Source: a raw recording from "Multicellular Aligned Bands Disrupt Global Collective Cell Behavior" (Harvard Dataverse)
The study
The authors confine primary pig aortic valve interstitial cells to circular collagen islands, nominally 400 µm across, printed on soft polyacrylamide gels (~20 kPa), and study collective cell behaviour. The deposit covers daily images of untreated islands, time-lapses, and islands depleted of calcium with EDTA.

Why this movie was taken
It is one of several time-lapses following single untreated islands for about a day; not chosen for any event. Cell type is inferred from the paper; culture age at the start is unknown; no stimulus is recorded. Grey: phase contrast, divided by each frame's median to reduce flicker. Red: the authors' overlay, inferred to be propidium iodide (dead-cell nuclei), applied at the start according to the paper; its brightness is uncalibrated and changes across the whole experiment, so fading does not show recovery or clearance. 50 frames; no clock or scale bar; about 30 min per frame and 1 µm per pixel are inferred. The crop follows the island; black margins are outside the camera field and may move. Abrupt whole-frame focus or shading changes are artefacts.

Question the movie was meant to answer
How, if at all, do cell arrangement, cell movement, the island outline and the location of dead cells change over about a day?

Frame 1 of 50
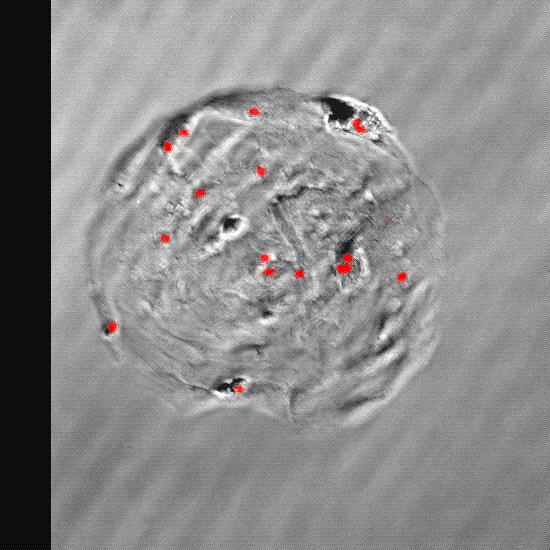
Porcine aortic valve interstitial cells, the fibroblast-like cells that maintain valve matrix, form a crowded, cohesive sheet on a collagen disc. Integrins anchor such cells to collagen, calcium-dependent cadherins join them to neighbours, and actomyosin tension passes through both. Because the soft gel beyond the collagen offers little to grip, the printed boundary confines the sheet. In other confined fibroblast-like cultures, cells elongate, align with neighbours and often curve along the edge, while pulling on one another and the gel. The movie tests whether this balance holds over about a day or whether arrangement, motion, outline and sites of death change.

The sheet now fills a nearly round island with a continuous rim, so adhesion appears to be withstanding its contractility. Cells along part of the rim lie in curved, edge-following bands, whereas interior texture is patchier and individual borders are hard to trace. Some straight ridges parallel the background shading, so they are weak evidence of alignment. Propidium iodide marks roughly fifteen sites, both interior and peripheral, where membranes have failed. Several coincide with dense, refractile clumps, including a large one at the rim, probably rounded dying cells or debris collecting there. One frame cannot show movement or tension.

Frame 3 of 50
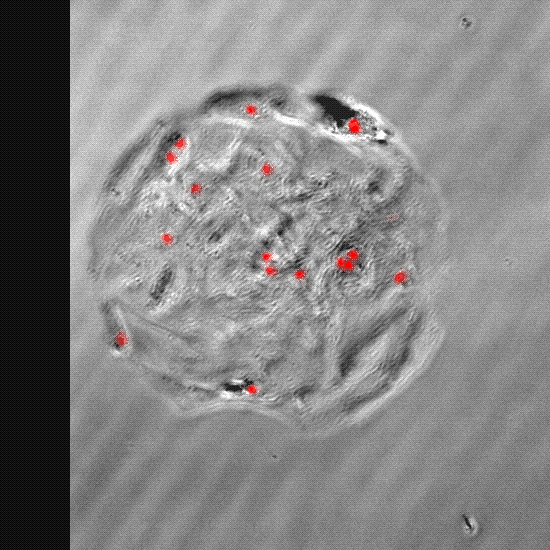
The edge cells are probably crawling along the boundary as a group while the interior stays more nearly in place. Over about an hour, every propidium-iodide-marked remnant along the rim shifts counterclockwise: by about 11–15 µm on the left and bottom, by only about 5 µm at the top. Most interior remains move a few micrometres. Dead nuclei cannot crawl, so living neighbours or the sheet beneath must carry them. In other fibroblast cultures, contact guidance along a boundary produces such edge flow, though local contraction pulling the rim could also displace them.

The living sheet is remodelling too: finer ridges near one side give way to a broader fold, and the rim becomes more scalloped, consistent with uneven actomyosin pulling. The island's overall width barely changes, so its adhesions still hold. One unlabelled refractile interior body loses its bright halo, either by flattening or through a focus change. The straight interior ridges also fade, reinforcing caution about alignment. No clearly new death site appears.

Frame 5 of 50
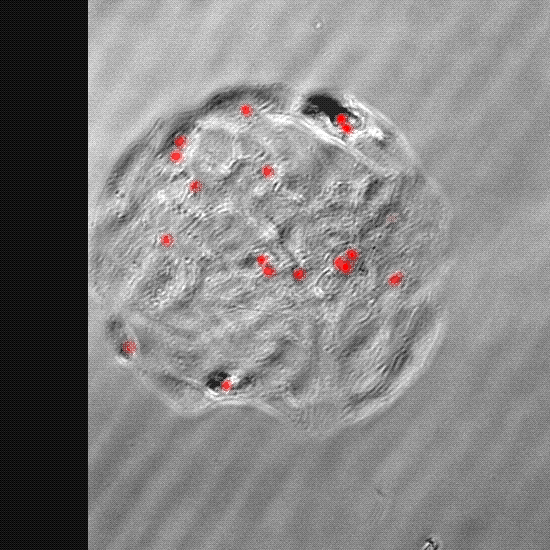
The rim is pulling and carrying material locally rather than circulating as one ring, which weakens the earlier idea of a coherent crawl around the boundary. The dead nuclei at the top and in the upper-right clump still creep counterclockwise by 4–8 µm, and the one at the lower left by about 11 µm, but the upper-left pair has stalled. The bottom clump has reversed: its nucleus travels clockwise by about 25 µm in an hour, so it and the lower-left nucleus approach each other. Rim cells shortening by actomyosin tension could draw them together, though opposing crawling or loose debris sliding over the sheet could also explain the convergence. The shallow indentation of the edge beside that clump persists without clearly deepening.

Most interior nuclei again shift only a few micrometres, so the central sheet is probably still well anchored. The broad lower-right fold gives way to finer texture, perhaps as the cells flatten, but a focus change may contribute. Two marked nuclei in the large upper clump separate more clearly, so they do not count as a new death, and no other new site is evident. The rest of the outline holds, although the left edge now meets the camera limit.

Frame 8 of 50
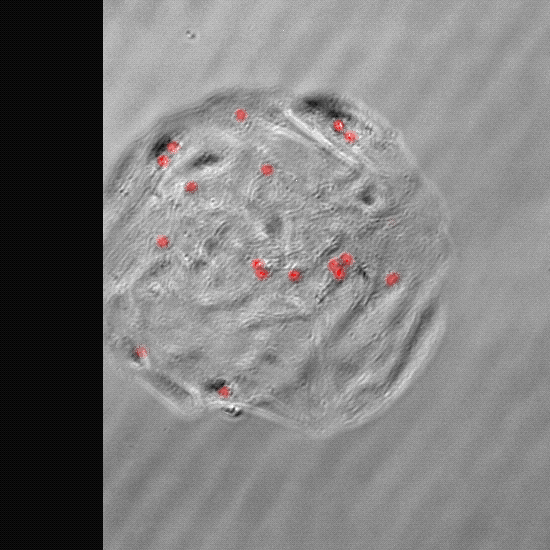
The rim is now probably under uneven tension, bunching in some places and stretching in others, rather than crawling steadily. The two dead nuclei at the upper left are pressed to about 12 µm apart, from about 20 µm at the start, then loosen again to about 17 µm; the dense mass beside them darkens, and straight ridges trail from it along the edge. Actomyosin shortening could heap cells this way, although loose remains may also be collecting there. Relative to the interior nuclei, which share a small offset, the lower-left nucleus advances another 18 µm or so counterclockwise.

The bottom clump has nearly stopped, so the opposing travel noted earlier was temporary. The nearby edge pulls straighter, as expected of a taut band between firmer anchors. An unlabelled body lodges against it, but whether it drifted in or was shed is unclear.

Inside, two dark hollows or thickened spots form and persist, consistent with local remodelling. Propidium iodide shows no clear new death site, though later deaths could be missed if little dye remains. The island's width holds.

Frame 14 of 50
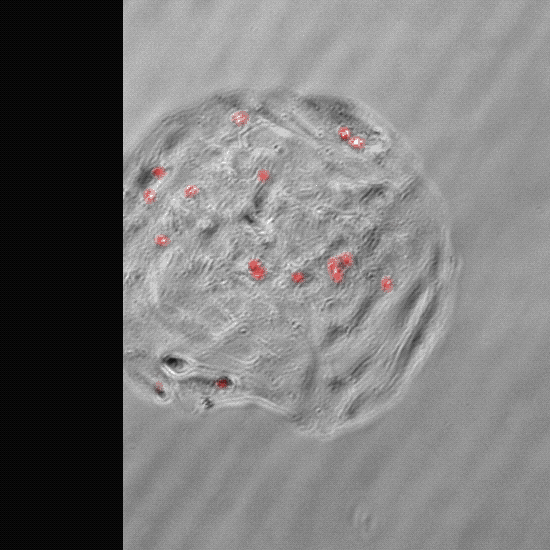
The left rim is now flowing as a slow but persistent local stream, so my earlier doubt about steady crawling was too strong for this arc. Over about three hours the paired dead nuclei slide counterclockwise by roughly 30–35 µm, drifting somewhat inward and spreading to about 27 µm apart, and the lower-left nucleus covers a similar 35–40 µm. The top nucleus stalls and most interior nuclei shift 10 µm or less. Edge-guided migration of living cells probably carries these remains, though one-sided contraction could contribute.

At the bottom, the rim draws inward with its dead nucleus and deepens the notch, as if actomyosin tension is locally exceeding adhesion. Parallel folds at the lower right persist.

Cells also round up. In the left interior two touching, haloed bodies about 19 µm apart, without propidium iodide, appear within half an hour and flatten into two neighbouring patches by the next half hour, probably daughters of a division. At the upper rim another unmarked cell rounds up with a long tail, then slims and blends into the sheet within about an hour; it may have contracted or been dividing, but I see no clear daughters. The interior hollows proved temporary, and no new death site is evident.

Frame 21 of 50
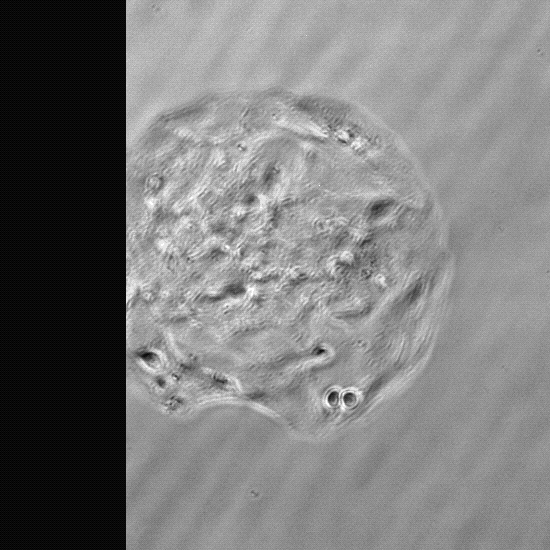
Cells in the living sheet keep dividing, and this division is the clearest so far. Near the lower-right rim, a dark rounded cell without propidium iodide becomes two equal, touching, bright-haloed bodies about 15 µm apart within about half an hour, very probably daughters just after cytokinesis. Mitotic cells typically weaken their matrix adhesions and stiffen their cortex, which explains the rounding. Other cells round briefly too: one by the lower-left rim elongates into a lobed body and then flattens, a single interior one rounds and blends back, and another above the bottom edge turns briefly lobed before drawing out again. Division is therefore a stronger candidate for the earlier tailed cell, though its daughters were never seen.

The bottom notch becomes a smooth concave arc, up to about 30–35 µm deep, as actomyosin tension slung between two firmer adhesions would shape it; in single cells such arcs are set by tension along the edge balanced against tension in the surface (PMC8391736). Rim debris shifts clockwise toward the lower left. The left stream slows, its paired dead nuclei moving only about 10 µm before their signal is lost.

The overlay fades to nothing everywhere, the lower-left mark first, so later deaths could now go unmarked. The lumpier interior may reflect cell rounding or focus.

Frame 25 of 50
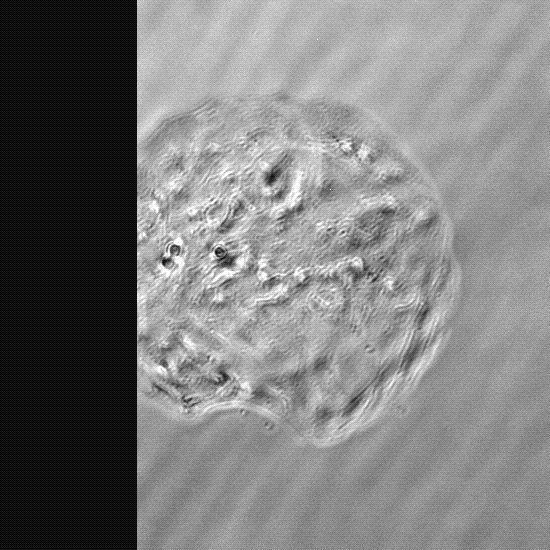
The newborn daughters near the lower-right rim respread within about half an hour, supporting the earlier reading of division. Their haloed round forms are replaced by dark, elongated cells lying along the edge, as expected when post-mitotic cells relax their cortex, rebuild integrin adhesions and take up the neighbours' alignment. I cannot trace each daughter individually into those bands.

Rounding continues in the left interior. One cell thickens into an elongated dark body and within another half hour becomes two touching lobes, probably another division, though less symmetric; blebbing or death remains possible without usable propidium iodide signal. A smaller round body nearby persists for about an hour and a half, drifting slightly while adjacent cells thicken and flatten. It may be loose or dying rather than mitotic. By the lower-left rim, a rounded cell gives way within half an hour to two dark bodies in line, about 20 µm apart, possibly daughters; a single rounded cell then stands just inside them for about half an hour before flattening, and I cannot tell whether it is one of them.

The concave bottom edge and overall outline hold, so local rounding does not break the contractile–adhesive balance. Sharper interior ripples may partly reflect focus.

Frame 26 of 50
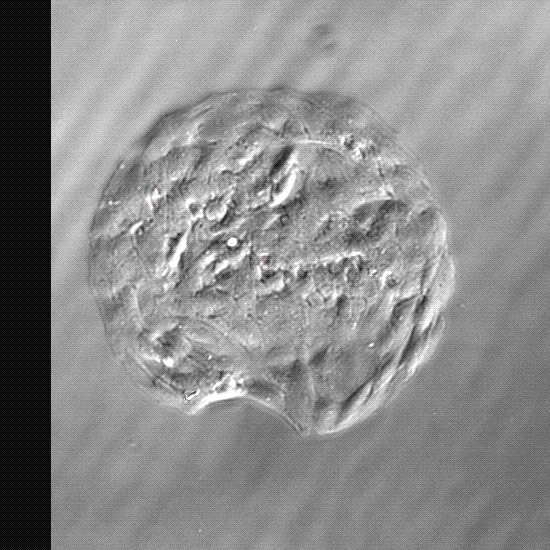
The living sheet stays intact while one interior cell, or a pair, has regained an elongated shape. Where the two-lobed body stood in the left interior there is now a narrow, ridged form along neighbouring folds. That fits daughters respreading after mitosis, but I cannot resolve two cells, so division remains unproven. Framing and focus are reset here, so the nominal half hour is less certain. The faint propidium iodide beside it coincides with a dead nucleus marked there since the start, so it is no sign that this cell died. The small round body stays compact and lies roughly 12 µm from its earlier place relative to its neighbours, favouring a loose or weakly attached cell or debris over mitosis; its switch from dark to bright is probably focus.

The left rim, back in view, is continuous. The bottom edge still spans its notch as a concave arc meeting a sharp corner, with a fold running inward from there, as expected if actomyosin tension converges on a firm adhesion. Propidium iodide is faintly visible again at about a dozen familiar sites, including the upper-left pair and the upper-right clump, so those remains were never cleared. One faint mark in the upper interior has no earlier counterpart; a cell may have died there while the signal was lost.

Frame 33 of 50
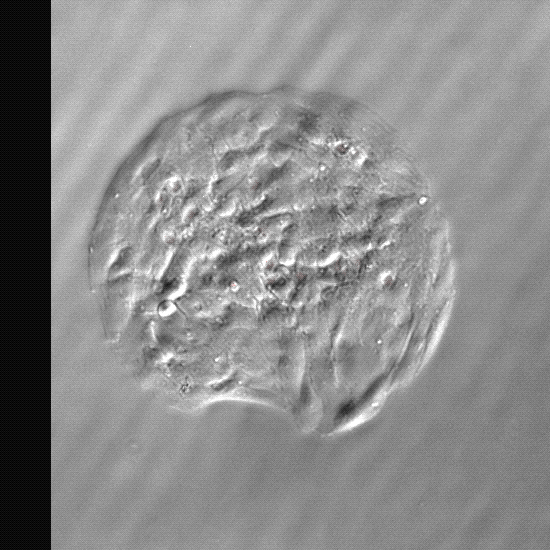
A weakly attached cell in the interior now appears to be dying. The compact round body hovers near its place, slips about 40 µm toward the bottom edge within roughly an hour, then stops and finally shrinks, with propidium iodide appearing at its position. No earlier mark lay within about 30 µm, so, assuming it is the same body, a detached cell whose membrane has failed is more likely than inert debris, and usable stain is not entirely gone.

A second remnant is on the move: the unfamiliar propidium iodide mark in the upper interior is carried roughly 45 µm toward the middle of the island over about three and a half hours, while the marked nuclei at the centre stay within a few micrometres. Living cells crawling or contracting beneath it probably transport it.

Living cells keep rounding briefly. The long ridged cell in the upper interior shortens to a haloed body, then blends back within about an hour; no daughters are resolved. A new rounded, tailed cell now stands in the left interior.

The bottom arc keeps nearly the same depth, about 25 µm, but a smooth lobe fills its right corner and the lower-left rim steps inward. Anchors there are probably slipping or cells spreading, though softer focus exaggerates this. Overall width holds.

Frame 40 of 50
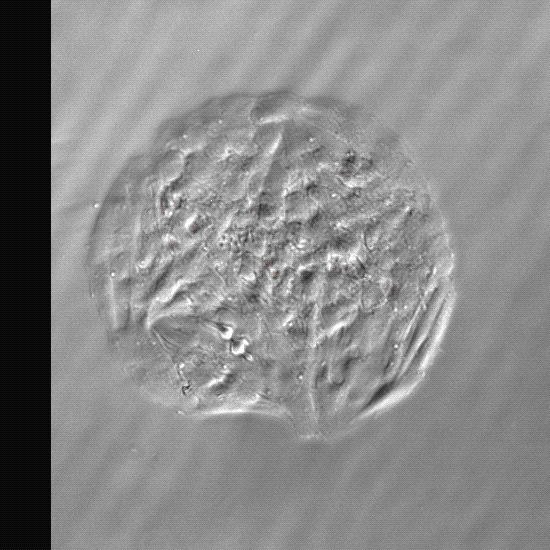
Cells in the sheet keep dividing, and two new divisions follow the mother's long axis. In the lower-left interior, a cell first stands out as a broad diagonal spindle, then within about half an hour becomes two bright, touching bodies along that same line, each with a thin tail, very probably daughters. Above the bottom corner, a rounded cell trailing a process toward the edge became two bodies in line with that process within half an hour; they drew about 40 µm apart and then flattened one after the other, very probably another division. In other cells, retraction fibres left by the spread mother can align the spindle this way (PMC4910015). The earlier tailed cell in the left interior simply respread, with no daughters resolved.

The sheet's upper half shifts as a block: propidium-iodide-marked remains there, including the upper-right clump, move about 10–20 µm toward the island's middle while the central marks stay put. The wandering interior mark travels another 40 µm or so. Contraction or flow of living cells probably carries them.

The bottom notch has filled by roughly 15 µm, leaving a shallow arc, so spreading or lower tension is outweighing inward pull. Folds now fan from one persistent point in the left interior, probably a focus of contractile tension. The dying body's faint mark disappears early, so its fate is unknown.

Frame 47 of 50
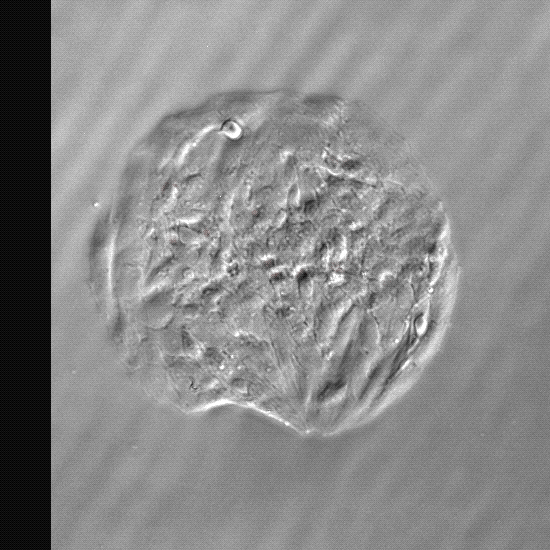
The lower-left division appears to be completed: its two daughters pull apart along the mother's axis and respread. One flattens into a dark spindle within about half an hour; the other stays oval for longer and moves toward the interior, taking their separation from about 40 to roughly 60 µm. The flattened daughter then becomes too faint to follow, and the oval one flattens too. Crawling in opposite directions on rebuilt adhesions probably drives this, and it strengthens the reading of division.

The nearby fold focus then disappears, while fine folds converge on the bottom corner instead. The bottom edge bows inward again by about 10–14 µm and runs taut to that corner, so the filling I described was temporary. Actomyosin tension has probably shifted to this firmer anchor.

Along the right rim, refractile bodies appear abruptly and mostly clear within about two hours, leaving a teardrop-shaped cell; rounding cells and passing debris are both possible. Near the upper-left rim one cell briefly rounds to a lens and respreads, and later another rounded, tailed cell appears, perhaps entering mitosis. Faint propidium iodide persists at interior sites, with no clear new death; the upper-left pair moves about 17 µm back toward the rim. Overall width holds.

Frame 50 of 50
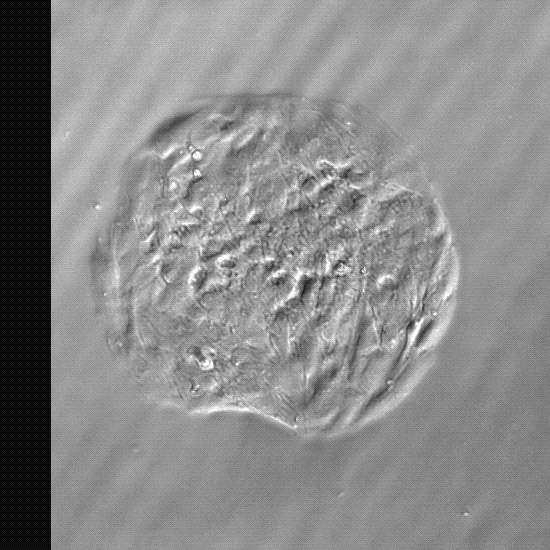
The cells keep rounding and respreading while the sheet holds. The tailed cell near the upper-left rim becomes a two-lobed, bright body within about half an hour, then blends into the sheet. Division is possible, but I cannot follow two daughters. The teardrop-shaped cell by the right rim draws out into a spindle along the edge, favouring a living, respreading cell over debris. In the lower-left interior, another cell thickens, then gains a bright halo, perhaps rounding for mitosis or beginning to detach.

Small, unmarked refractile spheres gather in the upper-left interior, most clearly in the last frame; they could be shed blebs, debris or loose cells. The fine folds toward the bottom corner fade and its arc becomes shallower, so tension there has probably eased again.

Central propidium iodide marks stay nearly in place, suggesting a well-anchored middle. That stability is regional, however: over the whole movie the marks followed in the upper half, from both rim and interior, have moved about 35–45 µm, most of them inward, while the central ones moved about 10 µm or less. Rim and cell shapes turn over and dead remains are carried, yet the island's overall outline persists; late deaths remain poorly measured.

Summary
Valve interstitial cells grip a collagen disc, probably through integrins, and pull on one another through actomyosin and cell junctions. Over about 24.5 hours, this sheet changes locally while keeping its overall width. In the first hours, rim-associated dead nuclei move while most interior ones barely shift. Between about 3.5 and 6.5 hours, those on the left rim travel about 30–40 µm counterclockwise, probably carried by living cells, then slow. Later, remains in the upper half shift toward the island's middle while central ones stay put. The bottom edge deepens into an arc about 30 µm deep by 8–10 hours, fills to about half that by 19.5 hours, bows inward again by 22–23 hours and eases by 24.5 hours, suggesting that tension and adhesion keep readjusting. Cells also round, divide and respread. Paired bodies at about 5.5, 10, 17.5 and 19.5 hours are probably or very probably daughter cells; the last pair separates to roughly 60 µm. One loose interior cell probably dies near 16 hours. Early propidium iodide marks lie both inside and at the rim.

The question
The movie answers partly. Arrangement changes locally: cells lie along parts of the rim, most clearly at the lower right (frames 8, 25 and 33), while the interior stays patchy and its folds come and go. Movement is uneven, with a temporary left-rim stream (frames 8–14) and a later inward shift of the upper half (frames 33–40) beside a steadier centre; no whole-island rotation is evident. The outline stays roughly round, with a fluctuating bottom notch (frames 25, 33, 40, 47 and 50). Dead nuclei mark both interior and rim (frames 1 and 8). Over the movie those followed in the upper half move about 35–45 µm, most of them inward, and central ones about 10 µm or less. Later deaths are only partly answered: the overlay is lost in frames 21–25 here and in another untreated island, then returns faintly at most old sites. One mark without an earlier counterpart then wanders through the interior, and another appears on the loose cell (frame 33).

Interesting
1. The bottom edge repeatedly bows and refills between apparent anchors. A contractile actin cable may compete with adhesion and spreading, as in the inward arcs of single cells on patterned adhesions (PMC8391736). The shape change is clear; the mechanism is a guess. Traction microscopy, actin and paxillin imaging, and laser cutting or myosin inhibition could test it.

2. Crowded cells still divide, and in two cases (frames 35–37 and 39–40) the daughters lie along the mother's long axis, as adhesion-guided spindles do elsewhere (PMC4910015). One pair moves to roughly 60 µm apart, so division could locally rearrange the sheet. I am fairly confident of the divisions, but two examples cannot establish an orientation rule. Histone and membrane reporters would allow divisions to be counted and daughters tracked; blocking mitosis would test their effect on folds.

3. Dead remains move in local, sometimes opposing directions at the rim and later inward across the upper half, while those at the centre stay nearly fixed. This suggests regional flow or contraction around a better-anchored centre. The displacement is well supported; active migration is only probable. Labelling living nuclei and tracking beads in the gel could separate crawling, pulling and loose debris.

